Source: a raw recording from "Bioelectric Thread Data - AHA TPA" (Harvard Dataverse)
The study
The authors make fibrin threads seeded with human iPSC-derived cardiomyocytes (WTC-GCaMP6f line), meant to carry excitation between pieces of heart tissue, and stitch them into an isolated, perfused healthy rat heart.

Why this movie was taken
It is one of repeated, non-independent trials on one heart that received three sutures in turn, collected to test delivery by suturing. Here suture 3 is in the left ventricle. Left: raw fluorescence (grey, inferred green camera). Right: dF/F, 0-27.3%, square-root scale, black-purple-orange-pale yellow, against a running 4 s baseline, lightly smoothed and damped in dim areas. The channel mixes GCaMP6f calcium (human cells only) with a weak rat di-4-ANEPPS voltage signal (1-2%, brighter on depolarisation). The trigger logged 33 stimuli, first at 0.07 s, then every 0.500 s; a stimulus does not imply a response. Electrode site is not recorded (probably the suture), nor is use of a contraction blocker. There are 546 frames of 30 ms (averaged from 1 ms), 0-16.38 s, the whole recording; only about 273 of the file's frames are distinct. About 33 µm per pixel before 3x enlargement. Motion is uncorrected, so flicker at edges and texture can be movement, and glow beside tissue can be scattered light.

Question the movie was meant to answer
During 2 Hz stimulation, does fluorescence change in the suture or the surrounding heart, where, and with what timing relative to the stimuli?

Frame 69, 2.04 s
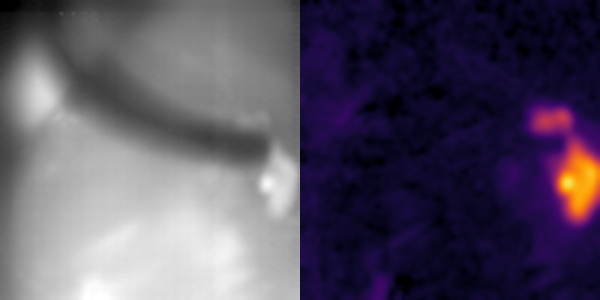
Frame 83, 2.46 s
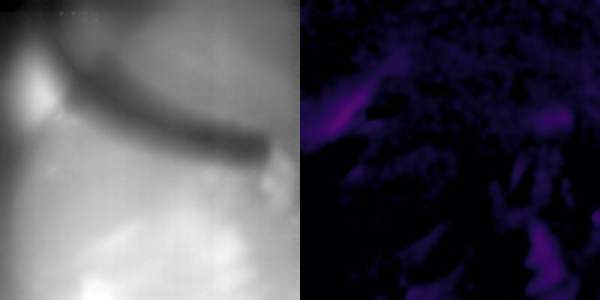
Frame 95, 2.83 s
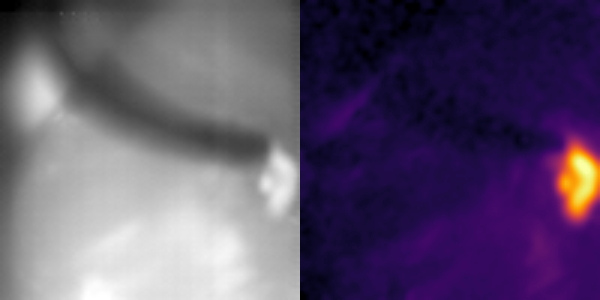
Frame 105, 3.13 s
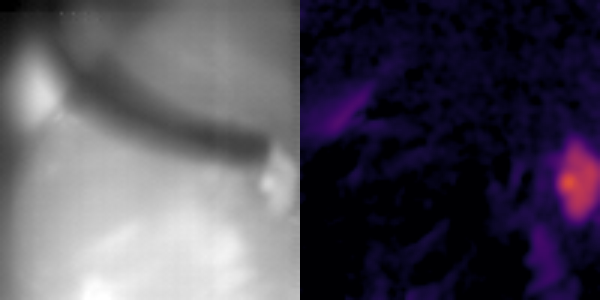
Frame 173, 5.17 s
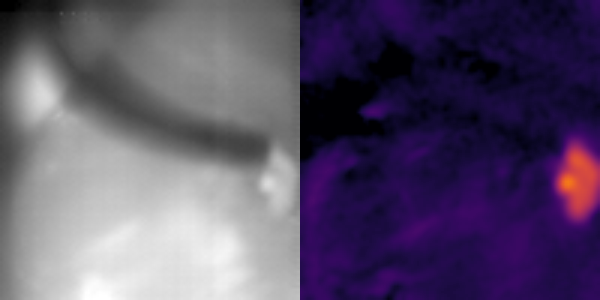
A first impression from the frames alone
Missed stimuli fall almost only on every second pulse, which is also a fixed phase of the rat heartbeat. Seen (from the notes' capture calls): numbering stimuli from 0.07 s, the misses are 2, 5, 8, 12, 14, 16, 20, 24, 26, 28, 30 and 32, so 11 of 12 are even. Rested stimuli are mostly odd, so a fairer test uses only stimuli arriving 0.5 s after a captured one. Of these, about 4 of 5 odd but only 4 of 15 even stimuli capture. The heart beats about three times per two stimuli. Odd stimuli therefore always come just before or at the ventricular glow (about 0.09 s before at 2.07 s, near coincidence at 16.07 s). Even stimuli always come about 0.08-0.15 s after a glow, when edge streaks suggest contraction, and slow drift moves them later as sustained 2:1 sets in. Inference: wall movement may change electrode contact or stretch the thread, or rat depolarisation may bias the human cells, so the heart would influence the suture even though the suture does not capture the heart. Numbers are small, and 2:1 runs preserve parity by themselves. A stimulator that alternates polarity or strength would give the same parity.

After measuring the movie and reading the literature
Skipped pulses mostly follow incomplete recovery
Human heart cells on a thread stitched into a rat heart missed 11 of their 12 skipped pulses on even-numbered pulses in one recording, but only 4 of 13 in the one repeat at that rate, and incomplete recovery from the previous beat explains most of the pattern, while a small bias from the rat heartbeat is neither shown nor excluded.

The deciding tests (an arrested heart, pacing rates unrelated to the beat, the stimulator waveform and 1 ms data) cannot be run here, and the one same-rate repeat did not reproduce the even-pulse pattern. The claim that the heart controls the misses is therefore not supported, though a small bias is not excluded.

Seen: in movie 027 the human patch missed 12 of 33 pulses, 11 even. Misses are all-or-none: no block of the patch rose at any of them, while every captured pulse gave a steep rise 0.125-0.205 s later. The rat ventricle beats independently every 0.331 s, so odd and even pulses fall in two separate parts of its cycle. In 026 the two windows are exchanged between odd and even pulses. It missed 13 of 33, 9 odd, 9 in the early window; the unrested comparison there is 4/12 early and 4/8 late.

Recovery organises most of this. Over both movies 24/24 rested pulses captured, 5/5 early and 19/19 late; second pulses captured 12/23, third 4/12, fourth 0/4. The second captured pulse was later than the rested one in 12/12. These are Wenckebach-like cycles. Cycles of two or four pulses preserve parity, and all nine after pulse 8 in 027 are of that kind. A recovery-only simulation gives this parity in 3% of trials without persistence, and 9-39% as persistence rises.

Several results go against that reading. Recovery alone does not separate hits from misses near 0.36 s, and two 1.5 Hz pulses failed after about 0.5 s. Second pulses captured 7/18 early and 5/5 late (p = 0.037). Persistence near 0.5, which fits 16/21 repeated outcomes, leaves p = 0.043 one-sided, 0.086 two-sided; stronger persistence gives 0.08-0.14, and keeping runs together 0.66. Rested latency is 5 ms longer early (p = 0.02), but 3 ms and not significant within 026, and confounded with drift; second-capture latency does not differ. The split was chosen after seeing the data, in one heart, with three 2:1 episodes. I put a heart-phase bias at 17%. Contact, stretch and electrotonic causes are all untested. The 1.5 Hz movie (22/24 captured, early window) is a weak test because recovery is longer.

Averaging to 30 ms cannot make or hide captures, but blurs small latency differences.

The nearest opened paper, PMC12900431, shows ratio locking of stimulated human iPSC heart spheroids; PMC2720971 models 2:1, 3:2 and 4:3 block. What remains new is only the setting: a thread just sutured into a beating rat heart. The record does not mention dropped beats, and no source paper was found.

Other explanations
(1) Heart phase adds a bias (contact, stretch or electrotonic), about 17%. For: second pulses captured 7/18 early and 5/5 late over two movies (Fisher p = 0.037), with 1/1 and 4/4 late; third pulses 1/5 and 3/7; cycle-order shuffle p = 0.025; simulation with persistence 0.5, roughly what 16/21 implies, p = 0.043 one-sided, 0.086 two-sided. Rested latency is 5 ms longer early (0.145 against 0.140 s, p = 0.02). Against: keeping runs together gives p = 0.66; persistence 0.7-0.85 gives 0.08-0.14 one-sided; only three 2:1 episodes supply most early misses; third pulses in 026 lean the other way (1/4 early, 0/3 late is flat to reversed); latency of second captures does not differ (0.183 and 0.175 s, p = 0.37); the rested latency gap is confounded with drift and movie, and is 3 ms, p = 0.35, within 026. The second-pulse split was chosen after seeing the data.
(2) Stimulator alternating polarity or strength, about 3%. Against: rested pulses of both parities capture, and 026 drops both parities in 3:2 runs. Waveform unrecorded, so not excluded near threshold.
(3) Spontaneous beats or phase resetting, about 4%: 0 of 63 upstrokes in three paced movies lack a pulse 0.125-0.205 s before, and none escaped in gaps up to 1.17 s.
(4) Imaging artefact, under 1%.

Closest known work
Nearest: PMC12900431 (opened at passages): hiPSC-CM spheroids under periodic optogenetic stimulation, with N:M locking and entrainment zones. Same: human iPSC heart tissue in simple ratios to a periodic drive. Differs: spontaneously beating spheroids and phase resetting, no host heart.
PMC2720971 (opened at passages): model cable with 2:1, 3:2 and 4:3 block near threshold. Same ratio family; theory only.
PMC4498815 (opened at passages): epicardial human GCaMP3 patches active but uncoupled from rat hearts. Differs: 4 weeks after implantation, BDM-arrested, no ratio analysis in the passages read.
PMC11968411 (opened): near-integer pacing and flutter rates give fixed-coupled patterns. Differs: patient ECG, supernormal conduction.
PMC5400084 (opened at passages): mechanical pacing of rabbit heart loses capture. Differs: no graft and no contraction-phase test.
PMC7523067: not opened; optical mapping of human grafts.
Left as new: only the setting, dropped-beat ratios in a freshly sutured thread on a beating heart.

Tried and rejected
Raw unrested comparison (p = 0.11 and 0.65). Recovery as a complete predictor (fails at 0.349-0.366 s and at 1.5 Hz). Grouping by recovery below 0.345 s: 1/8 early, 3/8 late, p = 0.57. Cycle-order permutation: 0.025 exchangeable, 0.66 in runs. The exchangeable test had 73% power at the observed effect size and 4% false positives, but fails for extreme effects. Sticky simulations: one-sided p 0.008 (none), 0.043, 0.083, 0.144 at persistence 0, 0.5, 0.7, 0.85. My first draft said latency was unaffected by phase; a check shows a 5 ms rested difference (p = 0.02), so that is withdrawn. Patch-side motion: unusable. Satellite above the vessel: fires after stimuli 4 and 18 in 027, once near 2.0 s in 025, not in 026; not explained.
Averaging: 30 ms means of 1 ms frames and the ROI mean cannot create or hide these captures (block check), but they limit latency to a few ms. The source file is said to hold only about 273 distinct frames; I found no identical decoded frames or pair pattern, so this is unresolved and adds caution to small latency differences. Right-hand dF/F was not used. The recording is whole, not an excerpt, but its start is mid-response, so pulses 1-2 have no known cycle position.

